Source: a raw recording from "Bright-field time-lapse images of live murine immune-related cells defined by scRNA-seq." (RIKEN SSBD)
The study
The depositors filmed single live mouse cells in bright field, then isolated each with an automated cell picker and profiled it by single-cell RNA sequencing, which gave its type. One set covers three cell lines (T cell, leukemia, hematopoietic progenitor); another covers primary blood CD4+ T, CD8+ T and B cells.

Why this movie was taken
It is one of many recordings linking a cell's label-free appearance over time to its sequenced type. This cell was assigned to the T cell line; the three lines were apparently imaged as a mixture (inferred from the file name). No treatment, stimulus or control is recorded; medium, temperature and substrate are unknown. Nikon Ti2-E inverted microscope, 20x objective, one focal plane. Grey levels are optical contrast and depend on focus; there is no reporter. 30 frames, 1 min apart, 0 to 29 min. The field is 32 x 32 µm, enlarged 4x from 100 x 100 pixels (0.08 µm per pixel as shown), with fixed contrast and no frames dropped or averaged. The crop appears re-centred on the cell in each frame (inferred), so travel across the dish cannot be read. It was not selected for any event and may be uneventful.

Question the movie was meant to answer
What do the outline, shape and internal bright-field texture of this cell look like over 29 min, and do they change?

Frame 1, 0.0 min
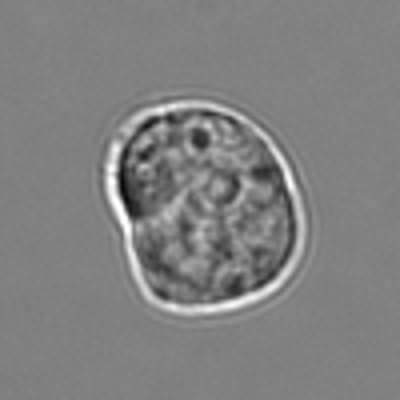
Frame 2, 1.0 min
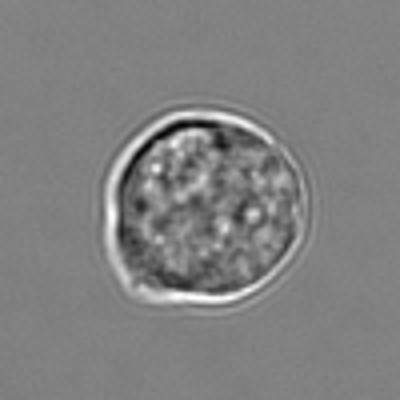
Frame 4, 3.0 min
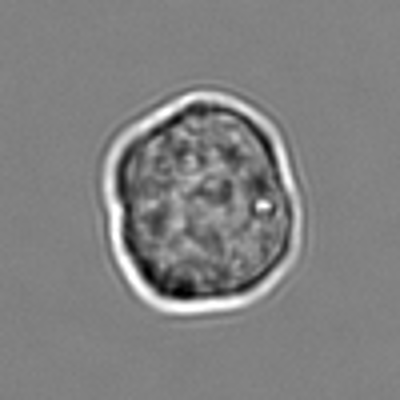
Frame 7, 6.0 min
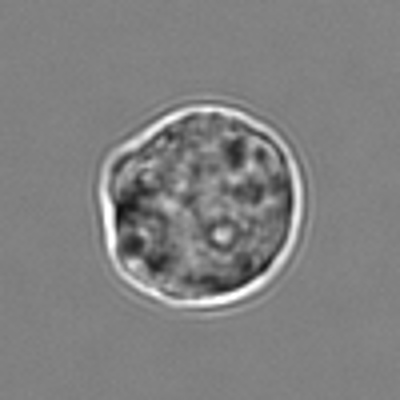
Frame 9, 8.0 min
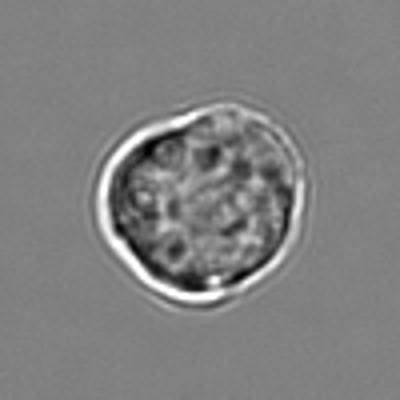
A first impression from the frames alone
The active margin appears to switch from the organelle-rich side to the opposite side at about 15–16 min. Seen: up to 14 min, notches and small lobes recur on one flank and its lower corner (notch at 0 min, corner at 1 min, notch at 5 min, dent at 7 min, notch and lobe at 9–11 min, flap and lobe at 13–14 min). From about 16 min that flank is mostly smooth. Most conspicuous deformations are then on the opposite half or the adjoining top and bottom margins (20 min flap, 21 min cap, 23–26 min lobes, 28–29 min point and notch). Exceptions before the switch are the bulges at 2 and 8 min. Dark granular material stays on the first flank from about 8 to 18 min, so a simple in-plane turn during the near-round stage at 15 min does not readily explain the switch. The summary describes early wandering and then a late bias; it does not describe repeated early use of the granule-rich side followed by reversal. Inference: a weak cortical polarity may flip relative to the organelles, or a weakened cortical patch may heal while another forms. With one cell and one switch, chance and out-of-plane rolling remain possible.

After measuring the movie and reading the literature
A T cell's dented side switches midway
In one filmed mouse T-line cell, the deepest dent in the outline lay on the left in 12 of 14 minutes and then on the right in 13 of 14, with no sign that the cell had turned over; the cause is unknown, and a weak, drifting cell polarity is the simplest guess.

Two parts of the finding failed first. The switch is not shown to be relative to an organelle-rich side: dark material has no stable side before 9 min, and within 9-19 min the notch counts are too few (4 left, 2 right, then 1 left, 4 right; P 0.24). Nor is a switch of an 'active margin' shown, since edge speed changes only weakly. Cortex state, front and rear, and travel could not be tested.

What remains is a change of shape. This near-round T-line cell, about 16 um across, keeps forming notches, corners and lobes. The deepest notch lies on the left in 12 of 14 scoreable frames up to 14 min and on the right in 13 of 14 afterwards. Convex corners change side too. With axis and split time free, p is 0.004-0.006 when minutes are kept together in threes and about 0.02 in fives, but 0.06 in eights. For the deepest notches alone it is 0.07 in threes and 0.14 in fives. The date of 15 min is soft.

A large turn of the cell at that moment is unlikely. Interior texture before and after matches best at 4 deg and is anticorrelated at 180 deg; the right half alone, without the dark cap, agrees. Inner and left regions fit best at 14-22 deg, so a small turn is possible. A roll out of the plane and sliding of the cortex were not tested.

Could processing have produced it? The crop is re-centred on the cell and one optical plane is seen. Re-centring hides travel but does not move a notch across the cell. Halo strength rose about 15% across the switch, so some change of focus or edge steepness occurred; the one-sided dimness stayed put, and notches are visible on both sides by eye. No averaging or dropped frames are recorded.

None of three testable sibling movies shows a notch reversal and two were too round; some sibling measures pass only the weakest surrogate.

Best guess (about 60%, inferred): a weak surface polarity drifted to the far side. Simulated drifting axes match it in 15-51% of runs with low to moderate noise but in under 2% with high noise; this cell's minute-to-minute memory lies between. Related behaviour is known in T cells lacking microtubules, blebbing progenitors and HL60 cells. This is one cell and one event; nothing is claimed for the line. Many cells with labelled myosin, centrosome and a surface bead would decide.

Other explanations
1. Pure chance, independent or briefly persistent notch sites (about 13%). For: post hoc choice from one movie; p 0.06 with 8-min blocks, 0.14 for the deepest notches with 5-min blocks. Against: p 0.004-0.006 with 3-min blocks.

2. A special flip: weakened cortical patch heals, an opposite one forms (about 10%). For: directions nearly antipodal; the simple drift model fits imperfectly. Against: one event, loose date, 0 of 3 testable siblings, no marker.

3. Turn or roll of the whole cell (about 7%). Against: best fit 4 deg, or at most about 22 deg in sub-regions; dark material stays left at 9-19 min. A 3D roll was not tested directly and cannot be in one plane.

4. Cortex sliding over the interior (about 5%). Not testable without a surface mark.

5. Focus, tilt or tracing artefact (about 5%). For: halo strength rises about 15% across the switch and the halo is always dimmer on the right. Against: that right-sided dimness is the same before and after (17, then 13 deg); the lobes and notches are visible by eye on both sides; dropping poorly traced frames changes nothing.

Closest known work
Nearest: PMC2808253 (passages opened): CCRF-CEM T cells with microtubules depolymerised move by blebs with unstable polarity and frequent turning. Same: a T-line cell whose polarity moves about. Differs: drug treated, migrating, rear marked. Left as new: only that one apparently untreated, near-round mouse T-line cell shows one change of dented side with little interior turn.

PMC4328143 (opened): blebbing in unpolarised zebrafish progenitors modelled as random contractility fluctuations; polarised cells show about 10 min persistence. Differs: embryo cells, stable blebs, confinement.

PMC5010735 (opened): runs alternate with blebbing tumbles that reorient cells by 56-68 deg on average. Differs: smaller turns, in vivo.

PMC8595366 (opened): weakly polarised HL60 cells reverse more readily. Differs: light-driven, in channels.

PMC5532237 (opened): Dictyostelium blebs prefer concave regions, a possible reason for notches to recur on one side.

PMC9337749 (opened): review; bleb-using cells can polarise in random directions without cues.

PMC10553818 (abstract only): reorientation of HL-60 cells.

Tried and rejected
A threshold mask was too ragged and was replaced by halo-ridge tracing. Halo dimness as an activity measure was rejected: it is a fixed one-sided asymmetry in this and other movies. Texture energy as a granule marker and single-frame rotation were too noisy, so 3-frame averages were used. My first reading, that halo strength shows no change at 15 min, was wrong and is corrected. My first drifting-axis simulation used one noise level (45 deg; 9-22%), too favourable; the range is now given. Whole-movie rolling is not measurable in one plane; texture memory is lower before 9 and after 20 min, so turning then is possible.

